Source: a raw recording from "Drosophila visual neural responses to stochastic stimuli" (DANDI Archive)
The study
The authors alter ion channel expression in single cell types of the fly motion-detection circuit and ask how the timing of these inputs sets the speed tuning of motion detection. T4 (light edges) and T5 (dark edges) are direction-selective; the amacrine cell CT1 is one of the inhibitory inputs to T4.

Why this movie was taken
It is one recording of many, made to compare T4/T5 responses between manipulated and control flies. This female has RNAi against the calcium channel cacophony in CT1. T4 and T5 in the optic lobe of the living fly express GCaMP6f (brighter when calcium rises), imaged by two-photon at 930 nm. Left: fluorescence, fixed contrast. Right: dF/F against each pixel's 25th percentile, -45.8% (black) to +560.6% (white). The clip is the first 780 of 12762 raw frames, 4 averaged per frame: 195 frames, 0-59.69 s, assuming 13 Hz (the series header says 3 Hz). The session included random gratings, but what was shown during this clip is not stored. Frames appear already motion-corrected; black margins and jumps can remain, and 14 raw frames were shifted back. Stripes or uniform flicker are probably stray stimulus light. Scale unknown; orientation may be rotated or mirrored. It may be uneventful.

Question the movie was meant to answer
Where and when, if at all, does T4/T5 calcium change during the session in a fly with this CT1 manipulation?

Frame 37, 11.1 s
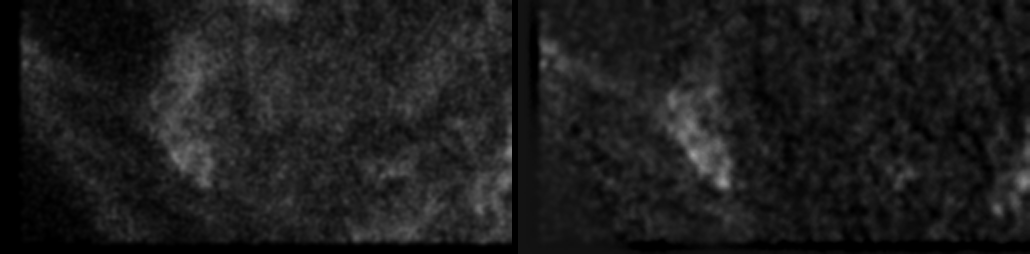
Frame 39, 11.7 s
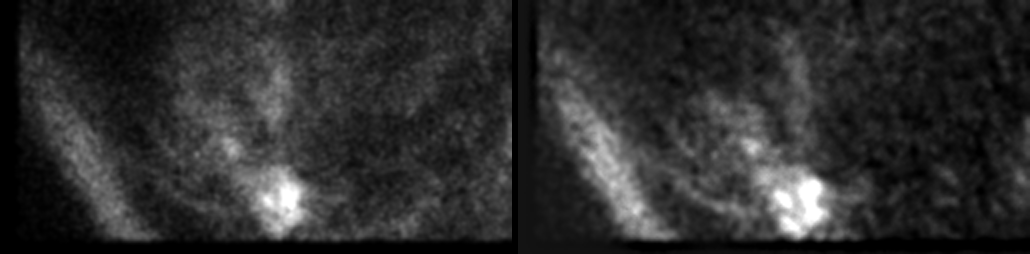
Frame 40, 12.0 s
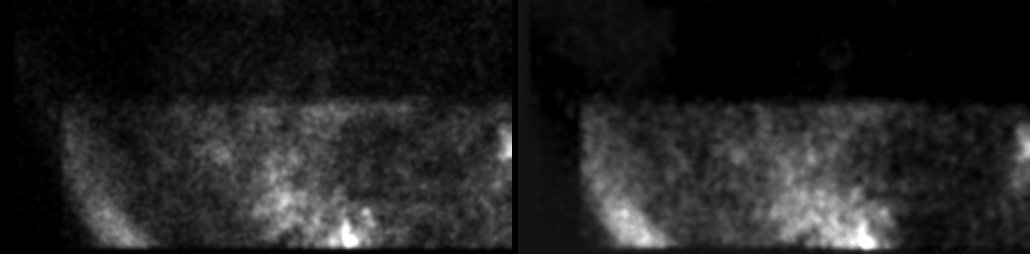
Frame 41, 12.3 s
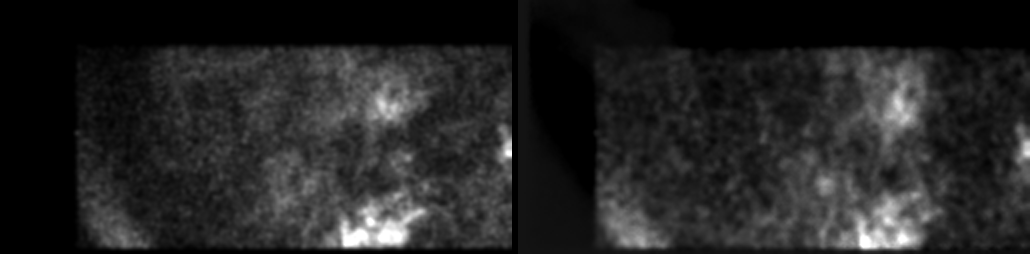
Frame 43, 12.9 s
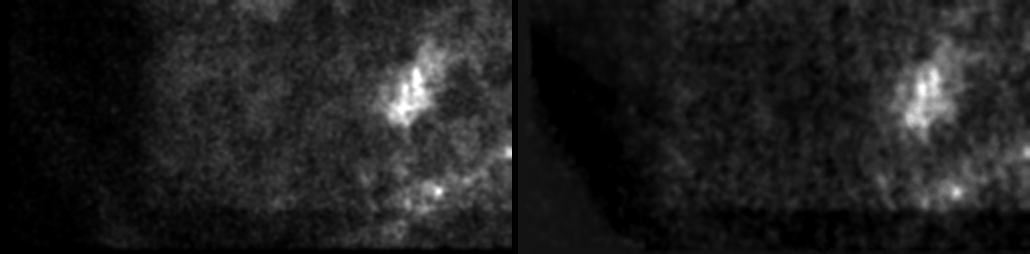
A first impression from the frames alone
The opening sequence seems to replay about 48.6 s later, minor patches included. Frames: at 8.3-10.2 s a far-margin cluster, a compact patch and an upper patch light up, and the strip-strand-band-end pattern follows at 11.1 s. At 57.2-58.5 s activity appears at what look like the same three sites, and the same strip-strand-band-end pattern follows at 59.7 s. The lead before the strip is about 1-3 s both times. The quiet spell also matches: 1.2-7.7 s against 50.8-56.0 s. Inference: the small pre-wave signals, which the notes leave as possibly spontaneous or focus drift, are locked to a repeating four-wave stimulus cycle. The match is imperfect: one far-margin spot at 58.5 s has no clear partner at 10.2 s, the broad band rise at 57.2 s is not obvious near 8.6 s, and the patch at 0.0 s has no partner near 48.6 s.

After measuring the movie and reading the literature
Fly visual activity replays after 48.6 seconds
In a fly's motion-detecting neurons, much of the opening sequence of lit-up spots, including small ones before the large sweep, comes back once 48.6 seconds later, and two of five other flies clearly share that delay, so it probably follows a looping visual test pattern rather than spontaneous activity.

First, the limits. There is no stimulus log, the clip holds one repeat of about 11 s, the predicted next wave lies outside it, and the source Methods could not be opened. Within these limits the replay is real and its probable cause is ordinary.

T4 and T5 neurons report local motion and map visual space, so an edge crossing the screen should light the optic lobe in an orderly sweep. The first reader noticed that the opening of this clip, small patches before the first sweep included, seemed to recur 48.6 s later. Comparing every frame's activity pattern with every other, a lag of 158 frames stands out (0.42). It does not depend on the sweep: frames 31-36, holding only the compact, upper and far-margin patches, match best at that lag among 175 windows (0.60, 95th percentile 0.19), and the compact patch trace correlates at 0.92 with itself 158 frames on. Registration and high-pass filtering leave this in place. Averaging four raw frames cannot create such a lag, and differing amplitudes exclude splicing.

The replay is not whole-field. Of 73 blocks, 24 have their own best lag there, and 11 of the 23 with a clear pre-wave rise. One far-margin spot and the band rise are far stronger on the second pass, the left half matches weakly before the wave, and the first frames do not match. The quiet spell's match is weak and does not survive registration.

Other flies carry the argument. Two of five, one the genetic control, show the same lag clearly, so the CT1 manipulation is not required. Two are mixed: one slowpoke fly matches in its pre-wave windows but in 3 of 67 blocks, and one CT1-RNAi fly in 20 of 74 blocks but not over the whole clip. One moved too much to test. Field-mean activity is aligned between the six flies, pairwise r 0.51 against a shuffled maximum of 0.35, and each fly fits the mean of the others best within 3 frames of zero shift. Some pairs align slightly better near half a cycle, as similar waves would. Spontaneous activity has no reason to share timing between animals.

I infer that a visual cycle of about 48.6 s runs in fixed phase with the recordings and drives both patches and sweeps in this fly. A plausible identity is the routine probe of light and dark edges in four directions; another study says its T4/T5 recordings always started so. That identity is untested here. Why some responses differ between passes (state-dependent gain, axial movement or an unrepeated stimulus part) cannot be decided.

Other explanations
1. Spontaneous or behaviour-driven bursts that coincide (0.05). For: amplitudes differ between passes, one repeat only, two flies mixed. Against: patch-only windows (frames 32-36) rank 1 near lag 158 in this fly and 3 others; timing shared between flies.
2. Spliced or duplicated frames (<0.01). Against: best frame match 0.80, and one spot is 1.15 against 0.18.
3. Motion, focus or motion correction (<0.02). For: black margins and shifted frames near 40-43. Against: residual in-plane shift 2 px or less, no bad frames in 1-37 or 159-195, result survives registration and high-pass. Axial shift cannot be measured.
4. Averaging, projection or excerpting (<0.02). Averaging 4 raw frames (0.31 s) and the single plane cannot create a 48.6-s lag; dF/F against one fixed baseline per pixel cannot either. The excerpt matters differently: the clip ends at 59.7 s, so just one replay is testable.
5. Waves about 39-40 frames apart resembling one another, as the whole account (0.03). For: secondary lags near 40 and 78. Against: here similarity is 0.37 at 158 against 0.07 at 39, 0.10 at 79 and 0.02 at 118.
6. For the mismatches alone: state-dependent gain, axial movement, or a stimulus part not repeated. Undecidable here.

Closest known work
Nearest opened: PMC13211874 (passages read). Its Methods say T4/T5 recordings always started with ON and OFF edges moving in four directions, used for automated ROI selection, with responses averaged over repetitions. Same: T4/T5 imaging with an opening repeated probe. Differs: another study; the passages give no 48.6-s cycle. What is left as new is only this dataset's period and the few responses that differ between passes.
PMC8371135 (passages read): bars and gratings repeated for four to five trials in fly motion-pathway imaging. Same: repeated trials. Differs: stimuli; no whole-field replay in the passages read.
PMC5582866 (abstract in search only, not opened): four directional subtypes of T4 and T5, so different sites should answer different edges; no replay mentioned.
PMC9651947 (abstract in search only, not opened): shared trial-to-trial gain in fly visual projection neurons; a lead for the mismatches, in other cells.
PMC9474608, the source: not openable.

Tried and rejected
Splicing: rejected. Motion-correction origin: rejected in plane. Sweep alone driving the match: rejected by patch-only windows. Any wave matching any other: rejected by lags 39, 79, 118. Whole-field replay: not upheld, 24 of 73 blocks. Firm match of the quiet spell: not upheld after registration. Not testable: a third cycle and the predicted wave at 71-72 s (outside the clip), stimulus log, axial movement.

